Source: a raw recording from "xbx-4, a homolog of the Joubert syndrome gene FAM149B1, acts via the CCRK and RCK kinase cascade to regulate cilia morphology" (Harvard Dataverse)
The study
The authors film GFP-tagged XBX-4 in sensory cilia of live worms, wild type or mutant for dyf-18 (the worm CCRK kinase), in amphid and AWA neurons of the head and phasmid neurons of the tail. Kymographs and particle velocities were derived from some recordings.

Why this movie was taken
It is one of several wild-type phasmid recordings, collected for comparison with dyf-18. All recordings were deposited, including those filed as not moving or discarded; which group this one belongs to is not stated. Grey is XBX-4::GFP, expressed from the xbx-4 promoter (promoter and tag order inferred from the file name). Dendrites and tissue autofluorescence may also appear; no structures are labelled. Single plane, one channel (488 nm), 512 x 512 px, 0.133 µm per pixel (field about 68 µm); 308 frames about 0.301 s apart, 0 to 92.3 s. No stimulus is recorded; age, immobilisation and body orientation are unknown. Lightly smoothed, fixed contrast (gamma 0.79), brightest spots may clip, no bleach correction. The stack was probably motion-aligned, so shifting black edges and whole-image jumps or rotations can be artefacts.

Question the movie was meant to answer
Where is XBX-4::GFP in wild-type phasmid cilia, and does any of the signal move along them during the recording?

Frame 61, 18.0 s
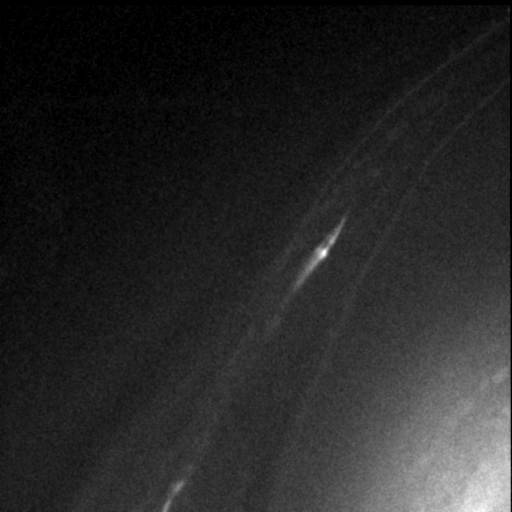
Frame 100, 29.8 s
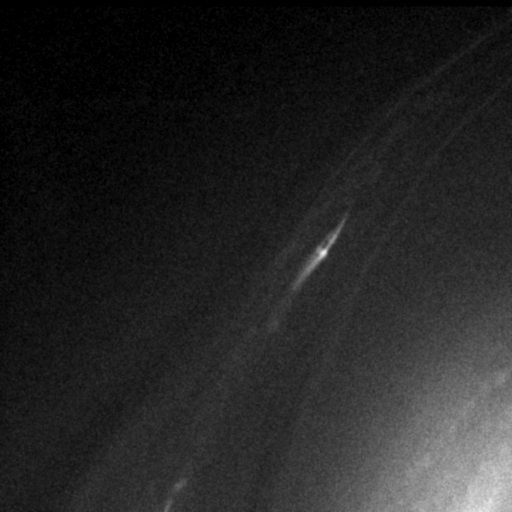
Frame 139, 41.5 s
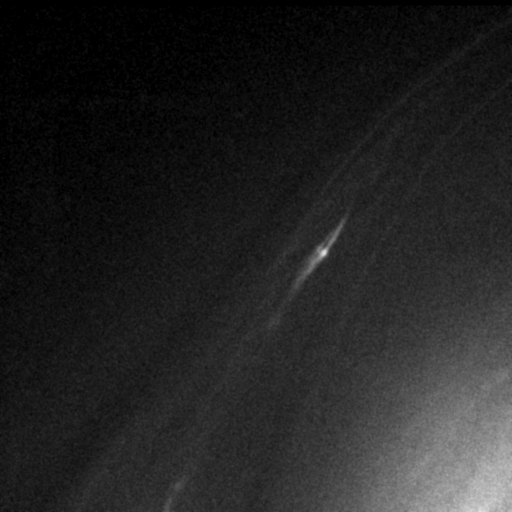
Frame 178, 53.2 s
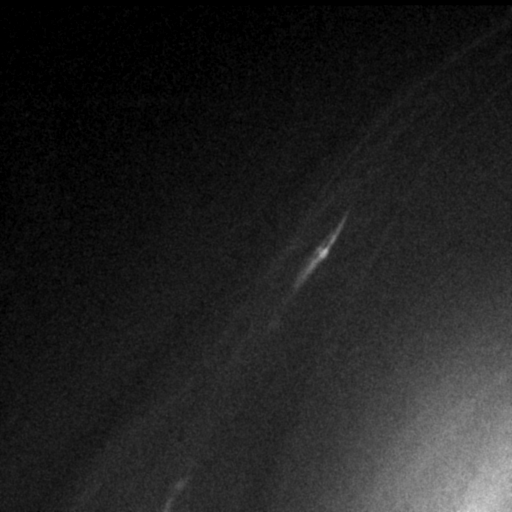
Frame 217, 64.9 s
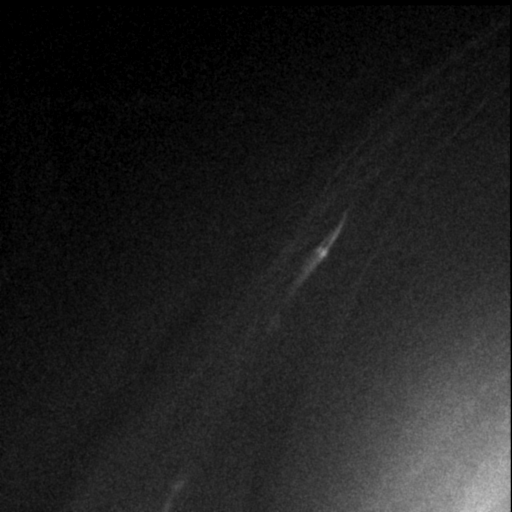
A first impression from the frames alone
Some XBX-4 drifts outward at 0.9–1.0 µm/s with no detectable return traffic. The notes, made at the full frame rate, record a net base-to-tip drift in the taper in every interval long enough to test after 18 s. The broader segment shows none and serves as an internal control. From other work, kinesin-2 trains move at this speed, so a minority of XBX-4 probably rides anterograde IFT. The profile stays constant, so outgoing protein must come back or be a small fraction. XBX-4 may leave its train near the tip and return by diffusion or in smaller, dimmer groups, unlike a core IFT subunit. Hidden retrograde trains remain possible, and the contact sheets alone do not resolve either direction.

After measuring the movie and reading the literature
Ciliary protein XBX-4 moves outward; return barely visible
In two of four normal worms examined, some of the disease-related protein XBX-4 moves out along a tail cilium at about 0.9 micrometres per second, as normal ciliary transport would carry it, while its return is too faint to see clearly but not shown to be absent.

The decisive tests, a second-colour IFT marker, a motor mutant or bleaching the distal cilium, cannot be run on this deposit, and two of four wild-type movies speak against a general rule. What follows is limited to that.

This movie resolves two adjacent ciliary bases with two cilia converging into one taper. The broad part on the other side is best read as distal dendrite (inference). 'Outward' means toward the tip.

The outward drift is real in the brighter cilium. In frames 61-186 intensity fluctuations travel at 0.9 µm/s, five to seven standard deviations above shuffled frames and absent from six parallel lines. Path width and detrending hardly matter. It is not equally secure throughout: 202-232 is borderline, 237-308 depends on flicker correction, and the broad segment drifts weakly toward the cilium in 124-186. The dimmer second cilium shows nothing.

Phasmid-wt_225 repeats it strongly (z 10). Phasmid-wt_215 and 217 do not, although simulated trains of equal relative brightness added to them would have been seen. The record warns that some recordings were filed as not moving. Two of two dyf-18 movies show slower outward tracks.

The speed lies between published middle and distal anterograde IFT speeds in phasmid cilia, so riding IFT is the simplest account, untested here. The record announces XBX-4 movement, kymographs and velocities, so movement itself is not new.

No return traffic is the thin part. Distally, return trains as bright and frequent as outgoing ones are excluded in 219 and 225 (0 of 60 simulations each). Return of equal protein in three times as many third-bright trains fits in 27% and 15% of simulations, twice as many half-bright in 12% and 3%. Over the full taper of 219 even equal return is not excluded (38%). The score favours few bright trains over many dim ones, and trains split at the tip in Chlamydomonas. Over its whole taper, wt_225 has an inward component near -1.3 µm/s, the published retrograde speed, above all 60 outward-only simulations but only about 2.3 s.d. above shuffled data. Retrograde IFT in dimmer trains is thus likelier; diffusive return, as for Chlamydomonas kinesin-II, remains open.

Averaging across the cilium, display clipping or registration is unlikely to create a direction, since off-cilium lines are null and wt_225 received no drift correction in processing. The source paper could not be opened, so whether it plots retrograde velocity is unknown. Overall: an ordinary IFT signature with an undecided asymmetry.

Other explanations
1. XBX-4 leaves trains near or before the tip and returns by diffusion, as reported for Chlamydomonas kinesin-II. 0.25. FOR: 2 of 2 wild-type movies with outward drift lack inward signal distally, and equal-brightness return is excluded in both. AGAINST: weak inward component over the whole taper of 225; diffusion was not measured. 
2. Residual motion, focus flicker, registration or averaging makes the drift. 0.08. FOR: flicker is strong before frame 123, and the result for 237-308 changes with the correction. AGAINST: synchronous flicker has no direction; off-cilium lines null; stable over path widths and detrending; repeats in 225, where no drift correction was applied in processing and residual shift s.d. was 0.09-0.16 px. 
3. Bleaching hides the return. 0.03 as main cause: the taper loses about 64% over roughly 81 s, a round trip takes roughly 11-12 s (inference). 
4. Bulk or extracellular flow. 0.04: speed and confinement to the cilium argue against it.

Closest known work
Source paper PMC8692433: tried, not available; its deposit reports XBX-4::GFP movement and velocities. 
Nearest opened: PMC3112216: IFT dynein light chain DYRB-1::GFP in C. elegans phasmid cilia, anterograde 0.79/1.20, retrograde about -1.3 µm/s. Same cilia and outward speed range; differs in that retrograde tracks are countable there (121 and 126 against 181 and 154 anterograde). 
PMC5662288 (opened): Chlamydomonas kinesin-II KAP-GFP moves mostly outward, retrograde traces rare, detaches at the tip and diffuses back; trains split at the tip. Same pattern as the proposed reading; other organism and protein. 
PMC11043347 (opened): single IFT motors and cargo entering phasmid cilia; about entry, not return. 
PMC9391949 (opened): XBX-4 regulates DYF-18; passages read give no XBX-4 transport direction. PMC13126320 (opened): xbx-4 behaviour; no transport data in passages read. PMC10281263 (opened): interview, mentions the paper. 
LEFT AS NEW: a possible lack of distal return of XBX-4, undecided.

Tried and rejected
Fourier power asymmetry: significant in 124-186 only (0.325, null s.d. 0.11), not in 61-123, 202-232, 237-308 or 61-186; noisier than lagged correlation. Direction-filtered kymographs paint streaks both ways, so the filter alone proves little; variance outward/inward 0.048/0.036 in 219, 0.067/0.058 in 225, 0.028/0.037 in 215. A first path midway between the two cilia was replaced. wt_215 inward traffic (z 6.1 in its first half) weakened to z 0.5-1.5 without registration and with full correction, while the simple correction kept z 4.4 distally; left undecided. Second cilium of 219: nothing. wt_217 dendrite side and dyf-18 scores are affected by motion or slow bright tracks; only direction and approximate speed are used for dyf-18.

